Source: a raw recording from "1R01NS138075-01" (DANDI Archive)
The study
Calcium activity of neurons in the anterior cingulate cortex was imaged in mice during five days of mirror exposure, with behaviour also recorded, to ask which neural circuit mechanisms underlie a mirror-induced self-directed behaviour.

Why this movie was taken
It is one recording of many from that collection, not chosen for what it shows, and may be uneventful. A freely moving adult C57BL/6J mouse (mouse02) carried a head-mounted one-photon miniature microscope (Inscopix nVista); this is deposited session 2. GCaMP6f brightens as calcium rises in active neurons. Left: fluorescence at one fixed contrast. Right: the same field, lightly smoothed, with diffuse background and each pixel's median in this clip subtracted; brighter means above that median, darker below. The clip lasts 59.45 s (171 frames, about 0.35 s apart, each averaging 7 raw frames taken at about 20 per second), from 4 min into a 32 min recording. Averaging blurs faster changes. No motion or bleaching correction was applied, so shifts of the field can look like signal changes. The scale is not recorded, the picture may be rotated or mirrored, and the file does not mark when the mouse faced the mirror; no behaviour is visible.

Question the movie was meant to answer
Does calcium in individual cingulate neurons change during a mirror-exposure session, and if so where and when?

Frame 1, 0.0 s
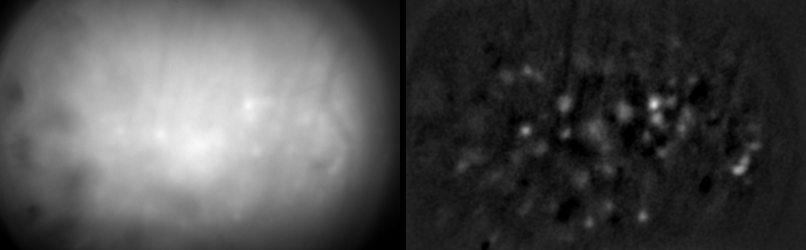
The anterior cingulate cortex is a medial frontal area whose excitatory and inhibitory neurons exchange signals with other cortex, thalamus and amygdala; other work links it to attention, pain, and social and self-directed behaviour. When one of these neurons fires, voltage-gated channels admit calcium, which binds the calmodulin part of GCaMP6f and brightens it within tens to hundreds of milliseconds. Pumps and exchangers then clear the calcium, so the signal from a short burst fades over roughly a second and reports spiking only indirectly. The experiment asks which cells change their activity while the mouse is in a mirror session, though nothing here says whether it is facing the mirror.

At this moment a scattered subset of neurons holds calcium above its own median for the minute. Two neighbouring compact, soma-like spots stand out in the close-up, with another active group near the edge of the field, among many weaker spots. Larger, softer patches are probably deeper, out-of-focus cells, and the diffuse glow in the raw view pools neuropil and scattered light. Dark patches are sites below their median, possibly cells that will be more active later, though a small field shift could also produce paired bright and dark spots.

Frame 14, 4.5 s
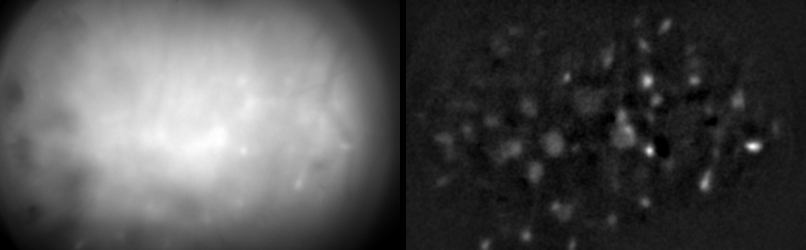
Activity passes from one set of cingulate neurons to another over these few seconds, rather than rising across the whole population. The upper of the two neighbouring somata noted earlier brightens further, peaks near 1.4 s, and is faint by 4.5 s. It takes about 1.7 s to lose half its signal, slower than the roughly one-second fade of a short burst, so its spiking probably tapered off instead of stopping at the peak. As it fades, a nearby cell lights by 2.1 s, dims slightly, and brightens again at 3.8 s, probably from renewed firing. The active group near the field's edge has faded by about 3 s, and a different cell there climbs from 3.8 s and is bright by 4.5 s, along with several broad, probably deeper, sources.

One elongated neuron stays bright from about 3 s with a faint line leading from it, possibly a dendrite. Streaks at 0.7 and 2.1 s are more likely vessels shifting, because the field moves sideways at those moments. The staggered timing of compact spots argues against motion as their cause, but shows no connection between these cells.

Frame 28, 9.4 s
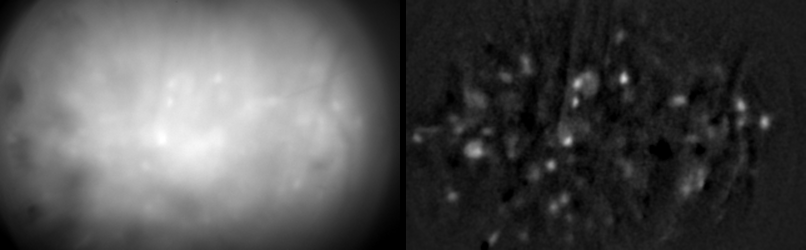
Cingulate activity keeps moving between neurons, on different time courses. A broad, round source that was already active at 4.5 s peaks near 6.3 s, dips, peaks again near 7.3 s and is nearly gone by 8.7 s. A second one emerges by 6.3 s, peaks near 7.3 to 7.7 s, then declines. These seconds-long signals suggest sustained firing or summed bursts, probably in slightly out-of-focus somata. The edge neuron bright at 4.5 s and the elongated one with its line both fade by about 6.3 s, while another elongated neuron inside the edge fires briefly and peaks at 7.7 s.

The sharpest event comes at 8.7 s, when two compact spots are bright along a thin line. The upper one is already rising by 8.0 s and the lower one follows about 0.4 s later. They may be two cells, or parts of one neuron and its dendrite. At 9.4 s both are dimmer and a third spot appears just beyond them, so their activity is not fully synchronous. The field is almost still while the line brightens, which favours calcium in a process over motion.

A fainter line seems to join a different small spot at 5.2 s and dims with it. The paired bright and dark streaks at 9.4 s coincide with a sideways jump of the field, so they are motion.

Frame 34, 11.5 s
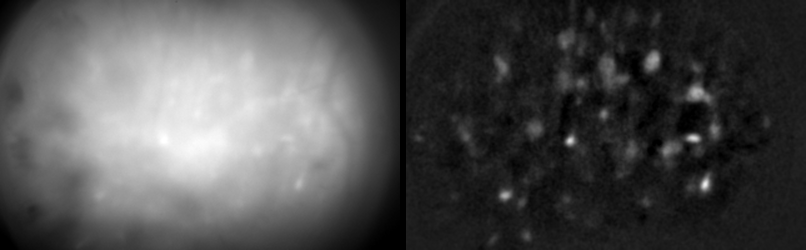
Cingulate activity hands over again, and this time one neuron dominates. It is the elongated cell that peaked at 7.7 s, firing a second, stronger bout at the same spot: weak at 9.8 s, strong by 10.1 s, brightest around 10.5 to 10.8 s and clearly dimmer by 11.5 s, standing out even in the raw view. GCaMP6f can respond to a single spike faster than this, so a climb over several frames suggests a burst whose calcium accumulates before clearance wins. The cell stays in place while neighbours fade, which argues against motion.

A second compact cell nearer the lower edge rises from about 10.5 s and is still bright at 11.5 s, as the broad source overlapping it declines; these are probably two cells at different depths. Of the two spots that lit along a line at 8.7 s, the lower dims by about 10.1 s and returns at 11.2 s without its partner. That favours two separate cells, one of which fires again.

From 10.8 s, several broad, probably deeper, sources brighten together. They could share an input, although a focus shift could contribute. A long-lasting dark patch shrinks as its calcium returns toward the median, while another darkens, perhaps partly through background subtraction beside bright cells.

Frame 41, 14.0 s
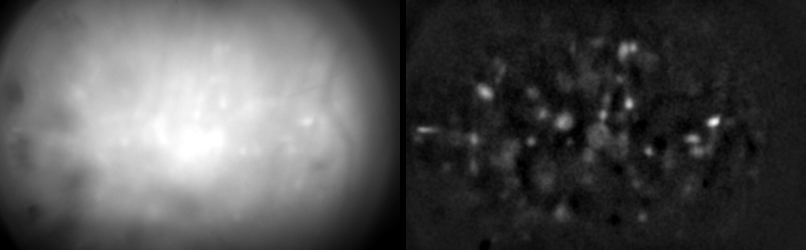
Activity is relayed again through the cingulate network, this time among closely spaced cells in mid-field. The strongest is faint at 11.5 s, peaks near 12.2 to 12.6 s and has clearly dimmed by 13.3 s; a neighbour follows almost the same course. By then a third cell nearby, silent at 12.6 s, is bright, peaking near 13.6 s. Rises within about a second and slower fades fit brief bursts followed by calcium clearance, though this order does not show that one cell drives the next.

A neuron near the field's edge is active by 12.6 s and dominates at 13.3 s. A thin curved line leads from it and fades as it dims, probably a dendrite sharing its calcium. On the opposite side, a narrow streak appears by 13.3 s and persists, perhaps another process.

The broad sources that rose at 10.8 s fade at different times, which weakens a focus shift as their sole cause; a new broad one, probably deeper, is active from 13.3 s.

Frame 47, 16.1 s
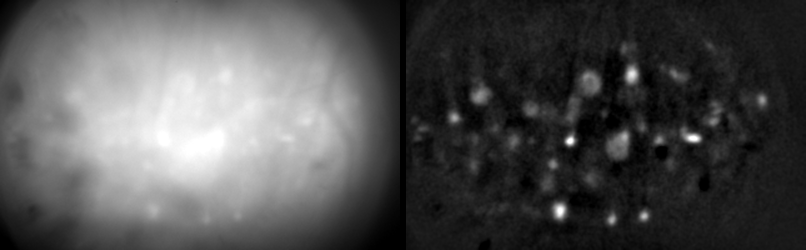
Cingulate activity slackens only slightly, then rises in many neurons at once: the active area about doubles between 15.0 and 16.1 s. The mid-field cells and the edge neuron from the last note fade by about 15.0 s, as does the narrow streak opposite. Meanwhile the elongated cell that dominated at 10.5 s fires a third bout in the same place. It turns bright at 14.3 s, strengthens to 15.4 s and then eases, so this firing lasts longer than the earlier bouts.

From 15.4 s, the mid-field spot that lit at 8.7 and 11.2 s switches on again and is brightest by 15.7 to 16.1 s, a cell above it climbs until 16.1 s, and three cells near the lower edge reach strong signals after a gradual rise. Shared input could explain the overlap, but faint parallel lines sharpen at the same time, so a small movement or focus shift may contribute.

Two broad round bodies also emerge. One becomes ring-like; it is about twice as wide as the compact neurons, so a defocused cell is more likely than a soma whose nucleus excludes GCaMP6f. The other grows as the compact spot touching it fades after 15.7 s: either two overlapping cells, or a dendrite and its soma.

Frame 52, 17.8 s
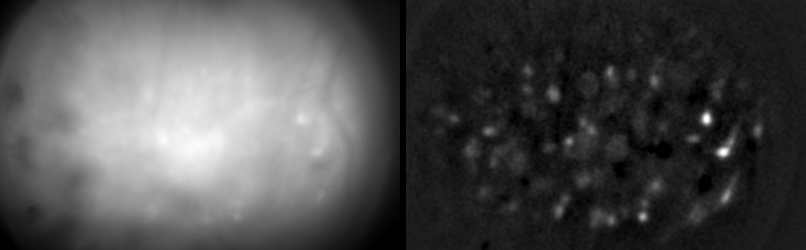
The cells that rose together near 16 s now clear their calcium, while activity shifts to neurons near the field's edge. The bright mid-field spot, the elongated cell and two of the lower-edge neurons dim over about a second, and the two round bodies fade in place at a similar pace. A third lower-edge neuron brightens again to 17.5 s, so it probably fires anew. The ring keeps its size as it fades, which rules against changing focus and fits a soma lying steadily out of focus.

The handover is staggered. A small cell beside the fading mid-field spot and a broad source below peak around 16.4 to 16.8 s; another compact cell peaks at 17.5 s. An edge neuron brightens sharply from 16.8 s and stays bright at 17.8 s, so it probably keeps firing. A second one below it climbs from 17.1 s along with a tapering line, probably a dendrite. A similar streak farther down rises in parallel; since both follow the curved edge near vessels, slight motion could contribute to the lines, but less easily to the compact spots.

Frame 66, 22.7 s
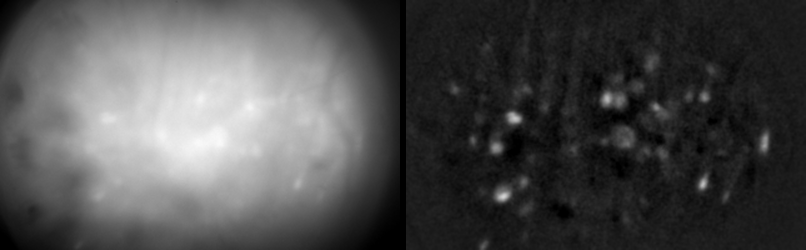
Cingulate activity moves inward from the edge and later reaches the opposite side of the field, through staggered bursts rather than one shared wave. The upper edge neuron dims first, the one below it is weak by 20.3 s, and the lowest, with its tapering line, stays strong until about then. Those different courses favour calcium signals over one common shift. Meanwhile a large, round, probably defocused soma in mid-field brightens to about 18.9 s and fades, and a compact cell overlapping it lights by 20.3 s.

An elongated source is active by 18.9 s and strongest at 19.2 to 19.6 s. As it fades, a compact spot with a tail beside it takes over and peaks at 20.3 s. The field jumps sideways at 19.6 s but not when the first source appears, so these may be two overlapping cells, or a dendrite and its soma. A cell above peaks near 20.3 s, and one between them peaks soon after and stays bright to 21.0 s.

A second round body climbs slowly from 19.6 to 21.7 s and loses nearly half its signal by 22.7 s, suggesting sustained firing in another defocused soma. By 22.7 s three compact neurons on the far side are bright, a mid-field pair is active, and an elongated cell near the edge has risen, so a new subset has taken over.

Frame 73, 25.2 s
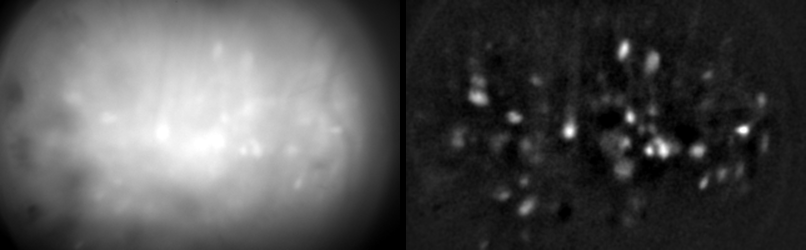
Cingulate activity concentrates in mid-field and recruits more neurons as the earlier set clears its calcium. The mid-field pair and two of the three far-side cells fade by about 24.5 s, while the third holds until then before dimming. An oval cell rises within a second, stays strong through 23.8 s and then eases; its elongated neighbour, barely visible at 23.8 s, is bright by 24.5 s.

Two adjacent compact cells brighten at 23.1 s but separate: one climbs to 24.5–24.8 s, while the other dips at 23.8 s and recovers. That mismatch favours two neurons with their own firing over one shared shift. A compact spot also grows inside the slow round body as the body fades, so these are probably overlapping cells at different depths.

By 25.2 s another cell has switched on sharply enough to show in the raw view, alongside new activity at both sides. Nearby dark patches deepen, which could be reduced calcium or over-subtracted background rather than inhibition.

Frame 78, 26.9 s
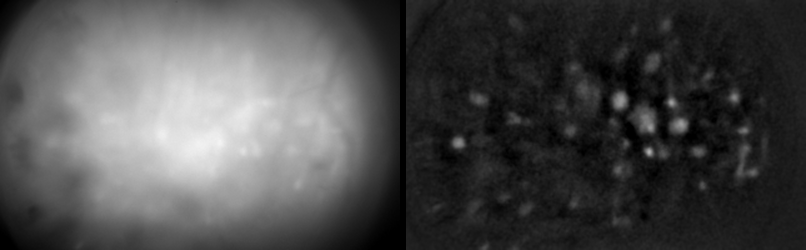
Cingulate activity shifts within mid-field as the cells active at 25.2 s clear their calcium together over about a second. The neuron that had just switched on is already fading by 25.9 s, so its burst was brief, and one of the two upper cells fades while its neighbour persists weakly.

Above the central dark patch, an oval neuron rises from near baseline to a peak at 25.9–26.2 s, then eases. A broad, lobed source beside it follows, strongest near 26.6 s, and a cell farther along climbs from 26.2 to 26.9 s. This could look like spread, but independent, staggered inputs would give the same order. The lobed source probably combines overlapping cells.

A larger diffuse source peaks at 26.2–26.6 s, probably deeper tissue. The dark strip between it and the oval neuron deepens and weakens with them, favouring over-subtraction rather than inhibition. Angular lines at the edge by 26.9 s may be processes or shifting vessels.

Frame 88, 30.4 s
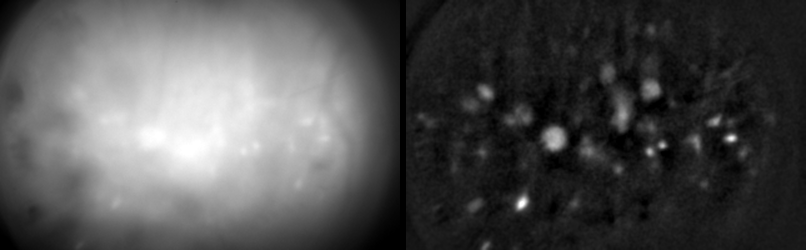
Cingulate activity passes from the mid-field cluster to a new, more widely spread set of neurons. The oval and lobed sources lose calcium over one to two seconds. A broader source overlaps the oval one by 28.0 s and fades by 29.4 s, probably a second cell at another depth.

Two small adjacent neurons show separate firing most clearly: one peaks near 27.6–28.0 s and then declines, while the other climbs to overtake it by 29.4 s. Fine parallel streaks sharpen from 28.7 s, suggesting brain movement, but a shift would not easily produce these opposite changes.

A large round body, absent at 28.0 s, appears by 28.7 s, hesitates, then rises strongly by 30.4 s, enough to show in the raw view, so its soma probably fires repeatedly or increasingly. A lower-edge neuron also builds gradually, whereas a cell on the opposite side switches on after 29.7 s. The elongated mid-field source is probably overlapping cells, since its parts brighten at different times.

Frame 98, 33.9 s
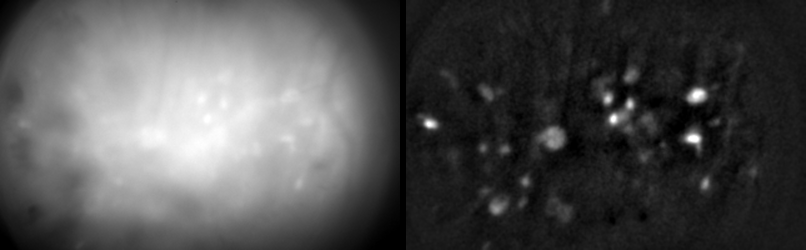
Cingulate activity concentrates again in mid-field, where closely packed neurons fire in staggered bursts while the two small neighbours and the lower-edge neuron clear their calcium. Nearer the edge, the neuron that dominated at 13.3 s fires again, peaking near 31.1 s. A compact cell above the elongated source appears by 31.5 s, peaks near 32.2 s and then fades; a spot beside it switches on by 32.9 s against a broader body, probably a deeper cell. The elongated source now separates: its upper end is brightest at 33.2 s and its lower end at 33.9 s, as the body between them dims. This supports overlapping neurons over one cell.

Nearby, a branched source brightens first along its tail, by 31.5 s, but its compact body peaks near 33.2 s. The body lies exactly where the elongated neuron fired at 7.7, 10.5 and 15.4 s, so it is probably that cell firing again, and the tail probably belongs to a second, overlapping cell, though separate dendritic activity is possible.

The large round soma dims, rises again by 32.9 s, then declines, fitting renewed firing. By 33.9 s, an oval neuron above the branched source and another at the opposite edge are strongly active.

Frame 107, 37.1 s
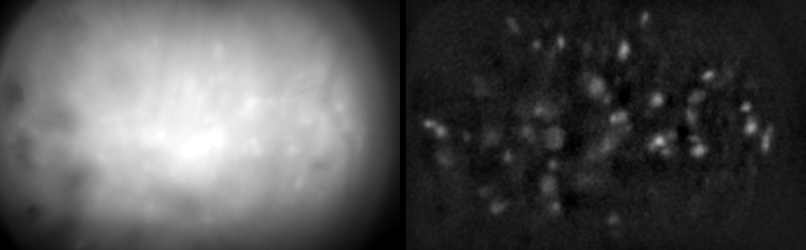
Cingulate activity disperses: a few strongly active mid-field neurons clear their calcium, and many weaker sources across the field replace them by 37.1 s. The oval neuron peaks near 34.3 s and fades over about two seconds. The large round soma rises again to 34.6 s before declining, consistent with another bout of firing in the same cell. The lower end of the former elongated source also rebrightens, to 35.7 s, as its upper end clears.

Recruitment remains staggered. One compact neuron is faint at 34.3 s and strong by 35.0 s; as it fades, a close neighbour appears at 36.4 s and exceeds it by 37.1 s. Another cell shows first as an elongated trace at 35.0 s, then as a bright soma with a short tail at 35.7 s, probably a proximal dendrite. Where the branched source had its tail, a separate round body rises from 36.0 s as the original body fades, strengthening the two-cell reading.

Several edge neurons switch on around 35.7–36.4 s. The diffuse diagonal band at 37.1 s could be neuropil or a shifting vessel.

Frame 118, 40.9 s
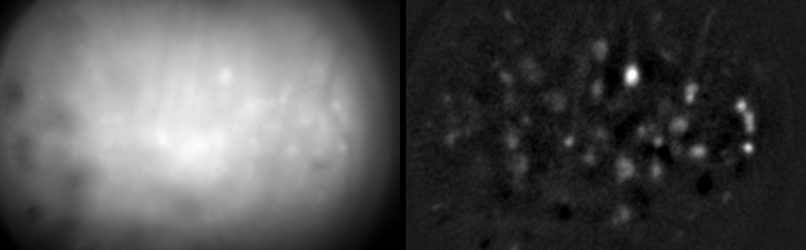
Cingulate activity moves through mid-field in overlapping, seconds-long bouts until one neuron dominates. The pair active at 37.1 s has largely faded by 38.5 s, when a compact cell and a broad, lobed source peak. Two closer-set cells replace them at 39.2–39.5 s and then dim. The earlier diagonal band is lost as the lobed source rises beside it, so its origin remains unclear.

The dominant neuron is weak at 40.2 s but bright enough for the raw view by 40.9 s. That steep rise in a fixed, compact soma suggests a strong burst, with calcium entering faster than it is cleared.

At one edge, a neuron strong at 38.5–39.5 s gives way to a close-set chain of active cells by 40.9 s. Small dark spots persist from about 38.5 s while their neighbours change. They are probably cells below their median calcium, though this does not show inhibition. Parallel streaks at 38.5–39.5 s suggest some motion, which could not easily produce these separate time courses.

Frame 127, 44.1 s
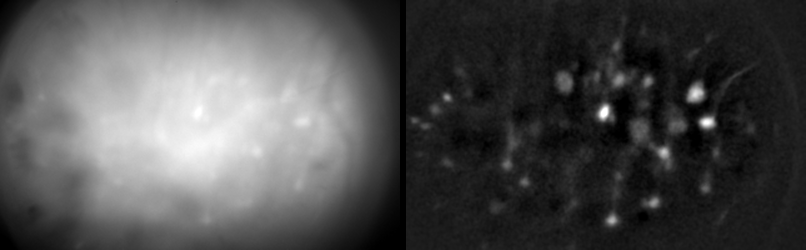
Cingulate activity leaves the dominant neuron and reaches a more scattered set, including cells that had been unusually quiet. The dominant soma peaks near 41.3 s and is lost by 44.1 s as calcium clears. The ring-like body below it, clearest at 41.3–42.0 s, also fades, and the edge chain is weak by 42.7 s.

Two touching cells rise together by 42.7 s, then separate: the lower fades while the upper stays strong through 44.1 s, favouring two neurons, one with prolonged firing.

Two dark spots from the last note become active. One is bright by 42.7 s and peaks near 43.4 s; the other, lower one lights by 43.0 s as an elongated source. This supports reading them as neurons temporarily below their own median, without showing what quieted them. Streaks at 42.7–43.4 s suggest motion, which may stretch the second.

By 44.1 s another compact neuron has switched on abruptly; the curved line beside it could be a process or vessel.

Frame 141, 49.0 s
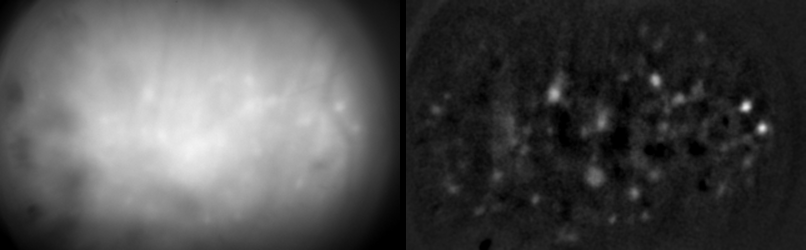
Cingulate activity builds into a strong mid-field cluster, subsides, then restarts mainly in different cells. A neuron just above the touching pair is only moderately active at 44.1 s but dominates the raw view by 44.8 to 45.5 s and fades over two to three seconds. Another, farther toward the edge, switches on at 44.8 s and has largely cleared by 46.5 s, so their bursts probably differ in length. The upper of the two touching cells holds its signal to about 45.5 s and then fades steadily. A different neuron, nearer the edge, dims to 44.8 s and then doubles to a peak near 46.2 s, suggesting renewed firing. The cell that had switched on at 44.1 s weakens by 45.1 s and the curved line beside it fades over about the same time, so a process remains possible alongside a vessel.

A broad round body peaks near 46.5 s; a lower one emerges by 47.2 s and remains as the first fades, probably two overlapping, defocused somata.

By 48.3 s signals are weak across the field, including the lower-edge neuron and far-side group that had stayed active. At 49.0 s two compact edge neurons are bright, with a few mid-field cells. Separate inputs could produce this restart; a behavioural trigger cannot be judged here.

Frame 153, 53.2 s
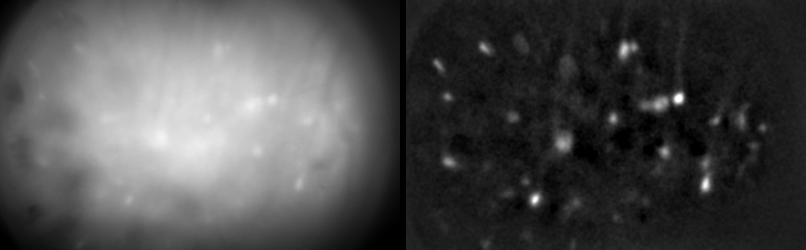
Cingulate activity empties from the two edge neurons and, after a sparse phase, restarts across much of the field. The edge pair peaks near 49.7 s and clears over one to two seconds, while a central soma fires briefly around 50.4 s. Another cell just inside the edge takes over at 51.1 s, at the same spot as the edge neuron seen at 13.3 and 31.1 s.

From 51.8 s, neurons at opposite sides rise on separate schedules. A far-side cell is already bright at 51.8 s, a lower-edge cell and an elongated neuron near the opposite edge are strong by 52.5 s, and a defocused round soma peaks at 52.8 s and is easing by 53.2 s. The brightest mid-field neuron is strong from 52.5 s, then broader neighbours and an upper pair join by 53.2 s. Shared input could explain this overlap.

The elongated neuron and a compact cell at 53.2 s light where dark spots had been, again suggesting temporarily quiet neurons. A straight line above the brightest soma appears and strengthens with it from 51.8 to 52.8 s while the field is almost still, so it is more likely a dendrite than motion.

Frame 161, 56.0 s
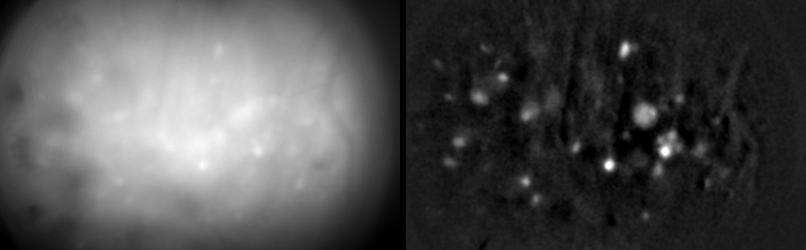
Cingulate activity contracts from its wide spread at 53.2 s into a few strongly active mid-field neurons, then recruits others. The defocused round soma and brightest mid-field cell lose calcium over one to two seconds. The line above that cell fades while its soma is still bright at 53.5 s. In other cortical pyramidal neurons calcium events are faster in dendrites than in the soma (PMC6974354), so a dendrite still fits, although the field also moves slightly at this moment.

In the upper pair, one neuron is strongest from 54.2 to 54.9 s as its neighbour fades, showing separate firing. The broader sources below them dim while a round body emerges at 54.2 s and dominates by 55.6 s, probably a defocused soma overlapping them.

A lower compact neuron climbs from 54.2 s until the raw view shows it at 56.0 s, fitting repeated or increasing firing. Another peaks near 54.2 s, dips, then rebrightens as close neighbours join it, suggesting a second burst. Parallel streaks at 55.6–56.0 s indicate motion, but it cannot easily explain these gradual, separate changes.

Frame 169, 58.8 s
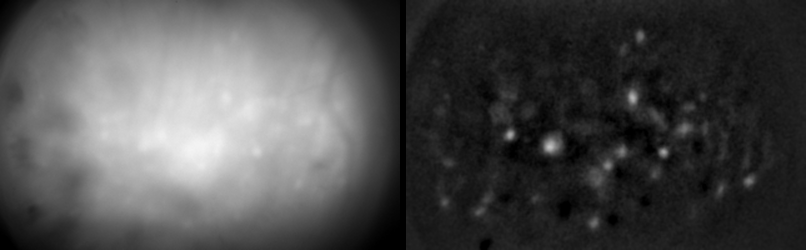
Cingulate activity leaves the strongest mid-field neurons and settles in a new set, again one cell at a time. The lower compact neuron loses about a third of its signal between 56.3 and 57.0 s and half by 57.4 s, then stays weakly active, whereas the rebrightened cell holds its signal until 57.7 s before dimming, so its firing probably lasted longer. The defocused round soma fades gradually, and a broad arching source rises by 57.0 s and lingers, perhaps overlapping deep cells or neuropil.

One soma is weak at 57.4 s and grows steadily to dominate by 58.8 s, suggesting repeated firing that loads calcium faster than it clears. A broad body below peaks near 58.4 s, and an elongated source becomes a compact bright cell by 58.8 s. Streaks and edge lines vanish by 58.4 s, fitting motion that subsides while cellular signals continue.

Across this minute, individual neurons clearly change on separate schedules, but nothing here links them to the mirror.

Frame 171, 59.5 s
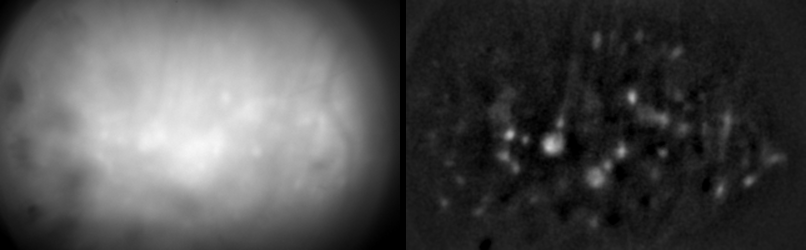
Cingulate activity is sustained in the dominant neuron while others switch on around it, so the minute ends mid-handover. The dominant soma dips slightly at 59.1 s and is bright across more of its width by 59.5 s. Renewed firing could top up its calcium, although a second overlapping cell might fill the broader outline. A small spot and a faint line appear just above it at 59.5 s, perhaps a dendrite; however, streaks and edge lines return at the same moment, so motion or a vessel is at least as likely.

The compact neuron above mid-field peaks at 59.1 s and then eases, while a farther one keeps dimming as calcium clears. A small cell beside the far-side neuron appears at 59.1 s and two more below it at 59.5 s, while the weak round body below mid-field brightens sharply. Motion may exaggerate these last changes, but it does not easily explain the staggered order.

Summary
Cingulate neurons admit calcium when they spike, and GCaMP6f brightens until pumps and exchangers clear it. Each signal is therefore a delayed, indirect record of firing. Throughout this minute, small and changing subsets of neurons were active, and several neurons fired repeatedly. One dominated at 10.5–10.8 s and lost half its signal in about 1.4 s; the same site had fired at 7.7 s and fired again at 14.3–16.1 s and near 33 s. Many neurons rose together near 16 s, then cleared while edge neurons took over by 17.8 s. Mid-field cells led from about 23 to 28 s. A large round soma rose strongly by 30.4 s, with further bouts at 32.9 and 34.6 s. Another neuron peaked near 41.3 s, at a site also active at 16.1 and 32.2 s, and previously dark sites lit by 43 s. Activity was sparse near 48.3 s, restarted at 49.0 s and spread widely by 53.2 s, then ended with one dominant soma still active at 59.5 s. Most signals halved in about 0.7 to 2.3 s, probably reflecting bursts of different length. Shared input could explain the overlaps, but the order of activation shows no connections.

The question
Partly. Calcium clearly changes in individual, probably neuronal, sources: compact spots rise and fall in place on separate schedules. The field moved by no more than about a tenth of a compact cell's width, which cannot easily produce this. Clear examples are the dominant cell at 9.8–11.5 s, the two small neighbours with opposite courses at 27.6–29.4 s, the round soma at 28.7–35.0 s, and the neuron that switches on by 44.1 s. Activity is concentrated in mid-field, with repeated episodes along the edges. The anatomical layer and direction are unknown. The movie cannot show whether the mirror matters, because it has no mirror timing, behaviour or control session. Broad sources, about twice as wide as the compact cells, are probably defocused and may overlap.

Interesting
First, some sites are active repeatedly. The dominant neuron of 10.5 s, a mid-field spot at 8.7, 11.2 and 15.7 s and the neuron of 41.3 s each return to within about a tenth of a cell's width, so I am fairly sure these are single neurons firing in separated bouts. The round soma at 30.4 s and the dominant one at 59.5 s are less alike: their centres differ by about a third of its width, so they are more likely overlapping cells. Motion correction and source extraction over all 32 minutes could test this, and whether bouts align with behaviour.

Second, the amount of activity waxes and wanes, with lulls near 22, 28, 38–40, 48.3 and 58 s and crests near 25, 33 and 45.5 s. It varies slightly more than when each site's trace is shifted independently in time (p about 0.05), but a clip from another session of this mouse and one from another mouse show no such excess. Shared input or arousal is possible and confidence is low; longer traces with pupil or movement recordings would test it.

Third, when compact neurons peak in a still field, a faint line tends to extend from one side only, in one shared direction (46% of 41 peaks, against 12% the opposite way). Another session of this mouse shows the same bias; the clip from another mouse does not. Motion or a vessel passing under the cell should show on both sides, so parallel dendrites, perhaps apical, are my moderately sure reading. Two-photon imaging of sparsely labelled cells would tell.

Fourth, a few neurons hold calcium for seconds while close neighbours change within about a second. Cell type, firing pattern or indicator level could differ; cell-type-specific GCaMP and electrical recording could tell.

